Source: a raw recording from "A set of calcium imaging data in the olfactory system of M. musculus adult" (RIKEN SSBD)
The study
In vivo two-photon GCaMP imaging (Olympus FV1000) of the adult mouse olfactory system, from sensory neurons to mitral/tufted cells, comparing activity during different nasal airflows and during odors at several dilutions.

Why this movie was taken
It is one of many recordings in that collection and was not chosen for what it shows. It films olfactory bulb mitral/tufted cells (dendrites in glomeruli, inferred) with valeraldehyde 1:1000 in continuous nasal airflow; a companion recording uses periodic artificial sniffs. Odor, dilution and airflow are inferred from file labels; the odor itself may be pulsed. Both panels show the same 509 x 24 µm strip, 0.66 µm per pixel. Top, gray: GCaMP fluorescence (variant not recorded), fixed contrast, lightly smoothed. Bottom: dF/F against the mean of 41-46 s, blurred 4 µm: black no change, red +30%, yellow +80%, white +150% or more, blue -25%, cyan -50%. 188 frames, 0.106 s apart, each the mean of 3 scans, covering 41.0-60.8 s of a 315 s recording. Stimulus times are not recorded; onset of the first of six presentations is inferred at about 48 s. No motion or bleaching correction.

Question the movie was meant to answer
Does fluorescence in this strip change around the inferred odor time under continuous airflow, and if so where, when and in which direction?

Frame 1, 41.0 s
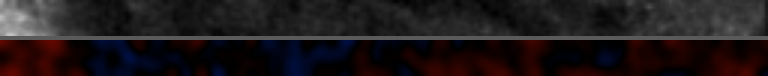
This strip probably crosses several glomeruli of the mouse olfactory bulb, where mitral and tufted cells spread their apical dendritic tufts. Sensory neurons expressing the same odorant receptor converge on a glomerulus and release glutamate onto those tufts. Depolarization and spiking then let in calcium, which GCaMP reports as brighter fluorescence, with a lag and a slow decay. Periglomerular, short-axon and granule cells inhibit the same principal neurons, so an odor can also push calcium below a tonically active baseline. In other work, sensory neurons also respond to airflow pressure, and sniffing paces mitral/tufted firing. Continuous flow should weaken that pacing, so the test is whether valeraldehyde, an aldehyde likely to engage only some glomeruli, excites or suppresses this tissue without imposed sniffs.

At 41.0 s, about 7 s before the inferred odor onset, the neurons appear to be at rest. One end of the strip holds a much brighter patch, perhaps part of a glomerular tuft with dense labeling or high resting calcium; the remaining neuropil is dim and mottled. Weak departures of both signs are scattered along the strip, including a slight excess in the bright patch. They could be spontaneous activity, photon noise or small tissue movements, and a single frame cannot separate these.

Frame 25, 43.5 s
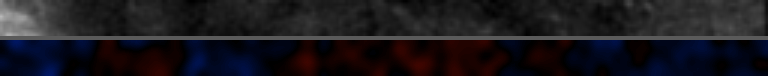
The mitral/tufted neuropil stays near its resting calcium level, with no sustained response before the inferred odor time. The slight excess in the bright patch does not simply fade: it flickers up by about 7% at 41.0, 41.3 and 42.1 s, then settles 4-5% below its mean by 43.0-43.5 s. Around 42.3-42.7 s much of the dimmer neuropil rises together by only about 2-5%, then returns to a mixture of small gains and losses by 43.1 s.

The patch fluctuates about twice as much as the second brightest parts of the strip, although its stronger signal should make it less noisy, so some of this may be real ongoing activity: tufts receive sensory and local-circuit input even without odor. The brief widespread rise spans hundreds of micrometers, probably more than one glomerulus, and is close to noise, so shared activity, a small focus change or chance all fit. Because the reference mean includes these seconds, small departures of both signs are expected. A valeraldehyde response would need to exceed this flicker and persist in the same place.

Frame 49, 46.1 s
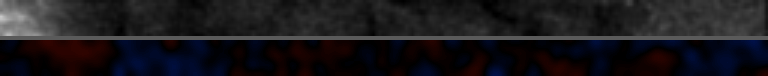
The mitral/tufted neuropil is still at rest, about 2 s before the inferred odor onset, and no part of the strip holds a calcium change. The largest departure is around the bright patch at 44.3-44.4 s, where the tuft rises by about 9% and its dimmer flank by about 6%, before both return to near their mean by 44.6 s. Elsewhere, weak gains and losses keep changing place, and much of the strip dips by a few percent around 45.6-45.9 s before becoming mixed again.

A short spontaneous burst in one glomerulus's tufts could produce the 44.4 s rise. The tissue does not shift sideways measurably at that moment, and the gain spreads through the tuft as well as its flank, so displacement of a bright edge is unlikely, although a brief focus change is not excluded. A companion recording of the same strip shows this tuft brightening and dimming with each artificial sniff, so it is airflow-sensitive, and small fluctuations in its sensory drive are plausible here. The brief rise is still small: a valeraldehyde response should be larger and outlast a few tenths of a second.

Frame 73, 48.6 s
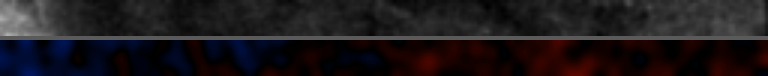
The mitral/tufted neuropil shows no clear response to valeraldehyde by about 0.6 s after the inferred onset. At 48.6 s the half of the strip away from the bright patch rises weakly together, but a similar rise in much of that region at 46.5 s, before the inferred onset, was gone by 46.9 s. The new rise therefore matches the earlier flicker unless it persists. Odor travel, receptor transduction and GCaMP's own lag could still hide an early response.

The bright patch and its flank stay mostly slightly below their mean from 46.5 s onward, longer than earlier dips there. This starts about 1.5 s before the inferred onset, so odor-driven inhibition is a poor explanation unless that time is wrong. Falling spontaneous input to this tuft is possible, but slow focus drift or bleaching would look the same. Brief dips in the middle of the strip partly recover between frames, so they do not show suppression.

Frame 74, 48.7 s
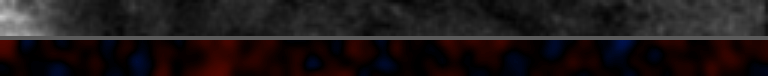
The mitral/tufted neuropil still shows no clear valeraldehyde response about 0.7 s after the inferred onset. The weak rise across the half of the strip away from the bright patch has already broken into small gains and losses, so it did not persist as an odor-driven calcium rise should. That rise was only a few percent, within resting flicker, and its loss in one frame fits noise.

The bright patch meanwhile returns from about 5% below its mean to about 2% above it, and neuropil farther along, beyond its flank, gains about 3%. This recovery counts against bleaching as the main cause of the earlier dip and weakens the case for slow focus drift. The tissue does not move sideways between these two frames, so a lateral shift does not explain the change. A small excitatory input could begin this way, but gains of this size occur repeatedly at rest.

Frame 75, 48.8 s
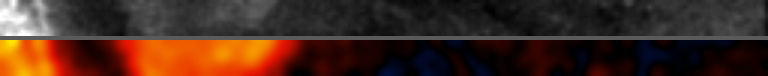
Mitral/tufted dendrites in probably two glomeruli are now strongly excited, about 0.8 s after the inferred valeraldehyde onset. Within one frame, the calcium signal rises by about 55% on average in the bright patch and about 45% across a separate stretch about 100 µm wide, close to the size of a mouse glomerulus. The tissue between them gains only about 5-10%, and the farther half of the strip stays near baseline. The second tuft, barely distinct at rest, now stands out with a sharp border.

Such a bounded, simultaneous jump fits sensory axons releasing glutamate onto both tufts as odor arrives, with local dendritic excitation probably synchronizing each tuft. Movement is a poor explanation, because it should not spare the neighboring neuropil. In a companion recording of the same strip, these are also the two tufts that brighten and dim most strongly with each 0.6 s artificial sniff before odor, so the first responders here are airflow-sensitive glomeruli. Their sensory neurons may already be near threshold under steady flow, or odor may simply reach them sooner. Persistence remains to be seen.

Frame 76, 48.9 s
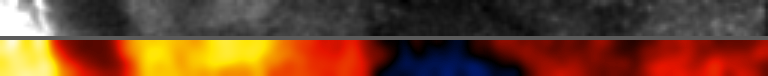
Excitation is growing in the first two glomerular tufts and reaching more of the mitral/tufted neuropil about 0.1 s later. The bright patch climbs to nearly 110% above baseline and the second tuft to about 70-80%, so the jump has persisted and built up. A stretch about 60 µm wide beyond the second tuft, near baseline at 48.8 s, now rises by about 35%. It is probably a neighboring glomerulus whose receptor has lower affinity for valeraldehyde, or whose tufts reach threshold later.

The gap between the first two tufts has now risen by about 20%; scattered light from the tufts or spillover of transmitter could contribute. The far end gains about 23% and a smaller area before it about 17%, several times their largest resting fluctuation, so the response has reached them too. Between these areas, about 55 µm of central neuropil dips about 5% below baseline. Lateral inhibition through periglomerular or short-axon cells could do this, but in this single frame the dip is no larger than resting fluctuations.

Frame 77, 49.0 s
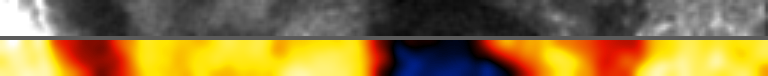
Valeraldehyde excitation now extends to mitral/tufted dendrites across most of the strip, with later-responding regions catching up with the first tufts. The stretch beyond the second tuft more than doubles its gain, from about 35% to roughly 95%, exceeding that tuft, which has nearly leveled off at about 80%. Its delay therefore does not mean a weak response, so low receptor affinity, which I suggested, is less convincing; slower sensory input or later dendritic recruitment fits better.

The far end rises from about 23% to roughly 95% as fine bright dendritic structures emerge. Between it and the dip, a smaller area reaches about 70-80%, probably part of another glomerulus. In the companion sniff recording the far end, this smaller area and the stretch beyond the second tuft likewise follow the first tuft by about one frame, so the order is not a chance of this trial.

The gap between the first two tufts stays weak. About 55 µm of central neuropil remains slightly below baseline despite strongly excited neighbors on both sides. Lateral inhibition is possible, but the dip has not clearly deepened.

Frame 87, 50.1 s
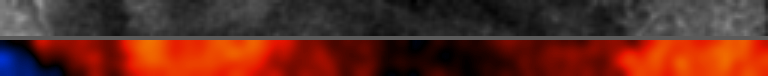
Valeraldehyde-driven excitation now overtakes the first tufts in the later regions, then waxes and wanes on regional schedules. At 49.2 s the far end averages about 140% above baseline, the strongest response in the strip, and the stretch beyond the second tuft reaches about 115%. The bright patch falls from about 120% to 17% by 49.4 s, rebounds to about 118% at 49.7 s, then drops below baseline by 50.1 s. The far end bottoms and re-peaks about 0.1 s later, near 49.5 and 49.8 s. The second tuft barely follows, holding about 75-90% until 49.9 s, then roughly halves.

The two peaks are about 0.63 s apart. No such cycle is evident in the first two tufts before odor, so residual breathing pressure alone is a poor explanation. The companion's artificial sniffs come every 0.6 s, so odor reaching the nose in two pulses at that interval is a likely pacer; recurrent inhibition or external tufted-cell bursting could also contribute, and two cycles cannot establish a rhythm.

The central dip averages about 4% below baseline through 49.9 s, longer than any such dip at rest, and ends as its neighbors fall. In the companion the same neuropil dips by about 12% during odor, which strengthens lateral inhibition.

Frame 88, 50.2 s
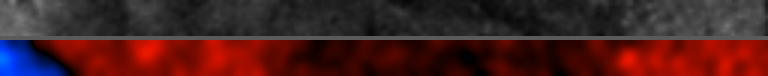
Mitral/tufted excitation is now collapsing across the strip, and the tuft in the bright patch falls further below its resting level. The second tuft and the far end each halve in 0.1 s, from about 40% to 20%, while the stretch beyond the second tuft falls from about 15% to 6%. The patch deepens from about -6% to -17% on average, reaching about -30% at its lowest, while its flank, which is the gap between the first two tufts, stays about 15% above baseline.

An undershoot in the tuft that peaked and fell earliest fits feedback inhibition from periglomerular cells silencing tonic activity, or loss of the tonic drive that airflow gives this tuft. Halving within 0.1 s does not require movement: GCaMP6f, if used, decays in about 150 ms in cortical neurons (PMC7378796), and in the companion recording the same tufts rise and fall with every 0.6 s sniff. The tissue shifts sideways by less than 0.5 µm, enough to change the tuft by only a few percent, and the companion shows the same undershoot after odor. The central neuropil does not fall with the rest; it sits about 5% above baseline, which argues against uniform dimming and fits release from lateral inhibition. This could be another trough or the end of the response.

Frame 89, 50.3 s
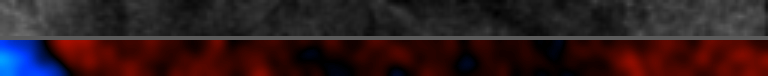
Excitation in the mitral/tufted dendrites is draining away almost everywhere, while the tuft in the bright patch sinks deeper into suppression. The second tuft falls from about 20% to 8% above baseline and the far end from 20% to 11%, both still above resting flicker; the stretch beyond the second tuft, at about 2%, is already back at rest. These losses fit a pause in sensory drive with clearance dominating, at a pace within reach of a fast GCaMP.

The patch deepens from about -17% to -25% on average, reaching -36% at its lowest, and its border with the raised flank stays put. A progressive undershoot with a fixed border fits continuing inhibition, or loss of tonic input, better than a momentary jerk.

The central neuropil keeps a faint gain of about 4%, near the upper edge of its resting range, so release from lateral inhibition remains possible but unproven. Another excitatory peak would mark this as a trough rather than the response's end.

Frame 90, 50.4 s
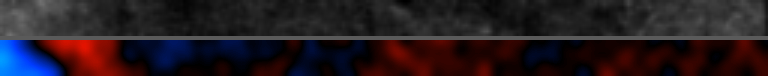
The odor-evoked calcium rise has now essentially run out in most of the mitral/tufted neuropil, with no new excitatory peak. The second tuft slips from about 8% above baseline to 2% below it, the stretch beyond it sits at baseline, and the far end falls from about 11% to 4%. Fading sensory drive and calcium clearance explain this, and the small dip is too weak to call inhibition.

The tuft in the bright patch stays near -25% on average, while its flank rises from about 11% to 17%. A sideways tissue shift does not explain the pair: no shift as large as half a micrometer is present, and moving this edge sideways would change tuft and flank in the same direction by only a few percent. The companion recording shows the same tuft falling and the same flank staying raised after odor, so a repeatable neural difference is more likely, probably separate dendrites in the flank that outlast the tuft. The center of the strip is raised by about 7%, now beyond its largest resting fluctuation, which fits release from the inhibition suspected during odor.

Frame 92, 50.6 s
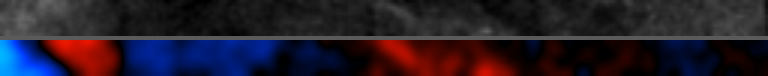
The second glomerular tuft is now sinking below its resting calcium level, as neuropil that stayed quiet during the odor peak gains signal. The tuft falls progressively from about -2% to -11% across most of its width, so the dip I called too weak for inhibition at 50.4 s is becoming a coherent undershoot. Periglomerular feedback, or a pause in tonic sensory input, could lower its calcium this way. The first tuft stays near -27%, down to about -40% at its lowest, beside a flank raised by about 20%.

The central neuropil climbs to about 12% on average and 20% or more along an oblique process, probably a dendrite, and at a small bright spot. Because this region dipped while its neighbors were excited, its rise supports rebound or release from lateral inhibition. A focus shift is a weaker explanation: the fine structure of the central and far neuropil is unchanged, and in the companion recording the same region also dips during odor and overshoots just as the excitation ends. A focus change locked to the odor is still not strictly excluded. The far end reaches baseline, with no second excitatory peak.

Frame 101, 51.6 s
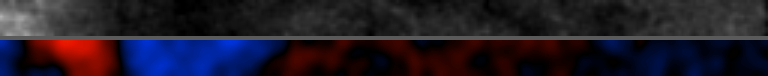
The two glomerular tufts are now leaving the odor response differently: the first regains calcium while the second stays suppressed. The first tuft climbs steadily from about -27% on average, near -40% at its lowest, to within a few percent of baseline at 51.6 s, fastest after 51.4 s. This fits inhibition wearing off or tonic sensory input returning. Its flank holds near 15-20%, so the two do not reverse together.

The second tuft settles near -16% across about 100 µm, with stable borders, for most of the second. The companion recording shows the same tufts below rest at the same stage, and there the second tuft's sniff-by-sniff rise and fall stops for about a second before resuming. Airflow-driven activity in this glomerulus is therefore probably interrupted after odor, by post-excitatory inhibition or by adapted sensory neurons, which makes a focus change an unlikely cause here.

The central rise is gone by 51.0 s without the second tuft recovering, so one reversible focus shift cannot explain both. Its brevity fits a short rebound more than prolonged release from inhibition. A small bright process between the center and the far end now stays about 5% above baseline. The far end remains about 3% below baseline, within flicker.

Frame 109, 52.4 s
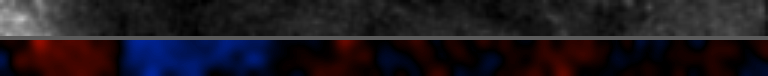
The second glomerular tuft stays suppressed but is beginning to recover, while the first tuft and its flank settle back toward rest. The second eases from about -14% to -9% by 52.4 s, still across about 100 µm. Now close to 2 s long and sharply bordered, this undershoot already outlasts the excitation it followed, as expected of waning periglomerular inhibition or sensory neurons slowly recovering tonic drive.

The first tuft hovers a few percent below baseline, dips to about -7% at 52.1 s, then rises slightly above it. Its flank drops from about 19% to 10% between 51.7 and 51.9 s, ending near 7%. The flank thus declines while the tuft is already near rest; with no measurable tissue displacement, a slower calcium decay in separate flank dendrites fits better than a shifting edge.

Elsewhere the neuropil flickers around rest, except for the small bright process, which stays weakly raised throughout and is strongest from 51.9 to 52.3 s. The companion shows a similar lasting gain in this process after odor, so it is probably a slow dendritic aftereffect of the response. No renewed excitation appears.

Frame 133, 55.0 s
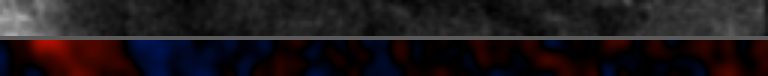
The second glomerular tuft is slowly escaping suppression, with no new odor-like excitation anywhere in the strip. Its deficit shrinks from about -10% at 52.6 s to -7% at 53.4 s and -4% at 54.1 s, deepens briefly to -7% at 54.6 s, and is only about -3% at 55.0 s, clearest on the side facing the first tuft. An undershoot lasting about 4 s and fading gradually fits waning periglomerular inhibition or sensory neurons recovering tonic drive after adaptation. Recovery argues against bleaching, and steady fine structure in neighboring tissue makes a lasting focus change less likely.

The first tuft's flank does not finish settling: it hovers near 5-11% and only gradually weakens, beside a tuft at or slightly above baseline. A slow decline over seconds fits lingering dendritic calcium or activity there better than displacement of the tuft's edge, since no sideways shift beyond a fraction of a micrometer occurs. The small bright process also keeps a gain of about 5%. The far end's brief gain of about 6% at 54.1 s is gone by 54.6 s, slightly above resting flicker but not lasting.

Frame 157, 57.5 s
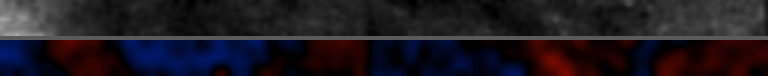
The second glomerular tuft has largely recovered, keeping only a shallow deficit, and no renewed valeraldehyde-like excitation appears. It fluctuates between about -2% and -7% from 55.1 to 57.5 s, turning patchy and then again covering most of its width, but without returning to its earlier depth. The first tuft now sits at a similar level, from about +2% to -7%, so slow bleaching or drift shared across the strip could account for much of what remains. Lingering inhibition or reduced tonic sensory input is possible but no longer needed.

The first tuft's flank falls to about 1% at 55.2 s and to baseline at 55.8 s, regains up to about 11% at 56.0-56.6 s, dips slightly at 57.2 s and rises again. At 56.7 s it is up by about 8% while the tuft interior is at -7%, yet the tissue has not shifted sideways, so edge displacement is not supported; independent weak activity in the flank or noise fits. The small bright process farther along stays weakly raised, by about 5%, with brighter moments such as 55.8 and 57.5 s. That steady gain continues its slow aftereffect and is not a series of separate spontaneous events.

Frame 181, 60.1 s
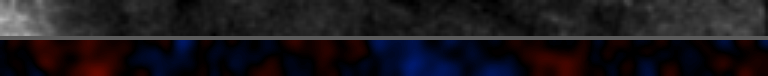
The second glomerular tuft drifts back toward rest, and no part of the mitral/tufted neuropil shows renewed valeraldehyde excitation. Its deficit deepens briefly to about -9% at 57.9 s, reaches zero at 58.3 s, then becomes a shallow -3 to -5% that blends into a similar weak dip in the stretch beyond it and the central neuropil around 58.5-59.2 s. By 60.1 s only small patches remain. The shared dip crosses glomerular borders, so by now slow drift, bleaching or common input is a better explanation than inhibition specific to this glomerulus.

The first tuft is mostly about 3-9% below baseline, apart from a brief return at 59.3-59.4 s, and reaches baseline at 60.1 s. Its flank fades to near baseline, touching -4% at 58.9 s, with small gains of about 5% later, so the slow aftereffect there has almost ended.

The most secure odor effect is the brief, multiglomerular excitation from 48.8 to about 50.4 s. The undershoot that followed it, repeated in the companion recording, is also likely real for its first few seconds; the weak deficit after about 55 s is not secure.

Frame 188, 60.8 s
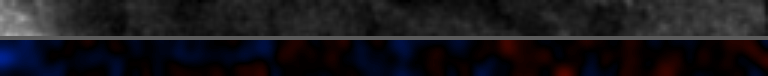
The mitral/tufted neuropil ends the sequence near rest, with no second valeraldehyde-like response. The first tuft's flank is at baseline at 60.3 s, rises to about 9% at 60.5-60.6 s, then loses the gain by 60.8 s. A brief spontaneous dendritic event is possible, and so is noise; no sideways tissue shift accompanies it. The tuft interior shares little of the gain and ends about 6% below baseline, within its usual fluctuation.

The second tuft is within about 1-2% of rest, so its earlier undershoot has not returned. The central neuropil instead sits about 3-5% below baseline until 60.7 s, then largely recovers. Because it can dip this much without excited neighbors, the size of its dip during odor is not proof of lateral inhibition; its timing, its rebound at odor end and its deeper repeat in the companion are the better evidence.

The best-supported answer is transient excitation of several glomerular regions, beginning at 48.8 s without imposed sniffs, followed by a few seconds of reduced calcium in the first two tufts.

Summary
In the olfactory bulb, sensory axons release glutamate onto mitral/tufted dendrites within glomeruli; depolarization admits calcium, which GCaMP reports, while local interneurons can inhibit the same cells. This strip probably crosses several glomeruli. From 41.0 to 48.7 s its neuropil stayed near rest, with only weak, shifting fluctuations. At 48.8 s two glomerulus-like regions jumped about 45-55% above baseline while their neighbors stayed quiet. By 49.0 s the stretch beyond the second tuft and the far end had reached about 95%, and at 49.2 s the far end peaked near 140%, the strongest response, but central neuropil dipped slightly. The excitation waxed and waned, then collapsed by about 50.4 s, probably as sensory drive paused and calcium was cleared. The first tuft fell to about -27% on average at 50.6 s and was near rest by 51.6 s. The second fell to about -16% by 51 s and recovered gradually to about -3% by 55 s. The flank between them stayed raised by up to about 20% and declined over several seconds. By 60.8 s most tissue was near rest, and no second odor-like response had occurred.

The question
Yes for this presentation, with both directions. Fluorescence rises around the inferred odor time: first in the first and second tufts at 48.8 s, then in the stretch beyond and the far end at 48.9-49.0 s. Most of it ends by 50.4 s. Its size, sharp borders and quiet neighbors exclude movement as the main cause. Decreases follow in the first tuft (50.1-51.6 s) and the second (50.6 to about 55 s). Sideways movement stays below about half a micrometer, and the same decreases follow odor in the companion sniff recording, so they are probably neural; inhibition and reduced tonic input remain unresolved, and a focus change locked to odor is unlikely but not excluded. One presentation without recorded stimulus times or a no-odor control cannot establish odor specificity or exact latency. Compared with the companion, continuous flow removes the sniff-by-sniff cycle of the first two tufts at rest but not the odor response.

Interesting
1. The two tufts that respond first are the ones most strongly paced by artificial sniffs in the companion, yet the regions joining 0.1-0.2 s later became as strong or stronger. Airflow-driven input may keep the early tufts near threshold, or odor may reach them sooner. I am fairly sure of the order, unsure of the cause. Repeat trials with faster scanning, dilution series and sensory-axon imaging could test this.

2. Excitation dipped and rebounded about 0.63 s apart, most clearly in the first tuft, despite continuous airflow and no such cycle in the first two tufts before odor. Odor arriving in two pulses is a likely pacer; recurrent inhibition or bursting by external tufted cells could contribute. Two cycles give low confidence; recording respiration and odor concentration during repeated trials, then blocking glutamate receptors locally, would help.

3. The second tuft's undershoot closely matched its excited area and outlasted the excitation, recovering over about 4 s. In the companion its sniff-driven cycle also paused for about a second after odor. This could be glomerulus-specific inhibition or adapted sensory neurons losing tonic airflow drive. Confidence is good in the pattern, low in the mechanism. Sensory-axon imaging and local GABA-receptor block would separate the circuit explanations, and a calcium-insensitive reference label would settle focus.

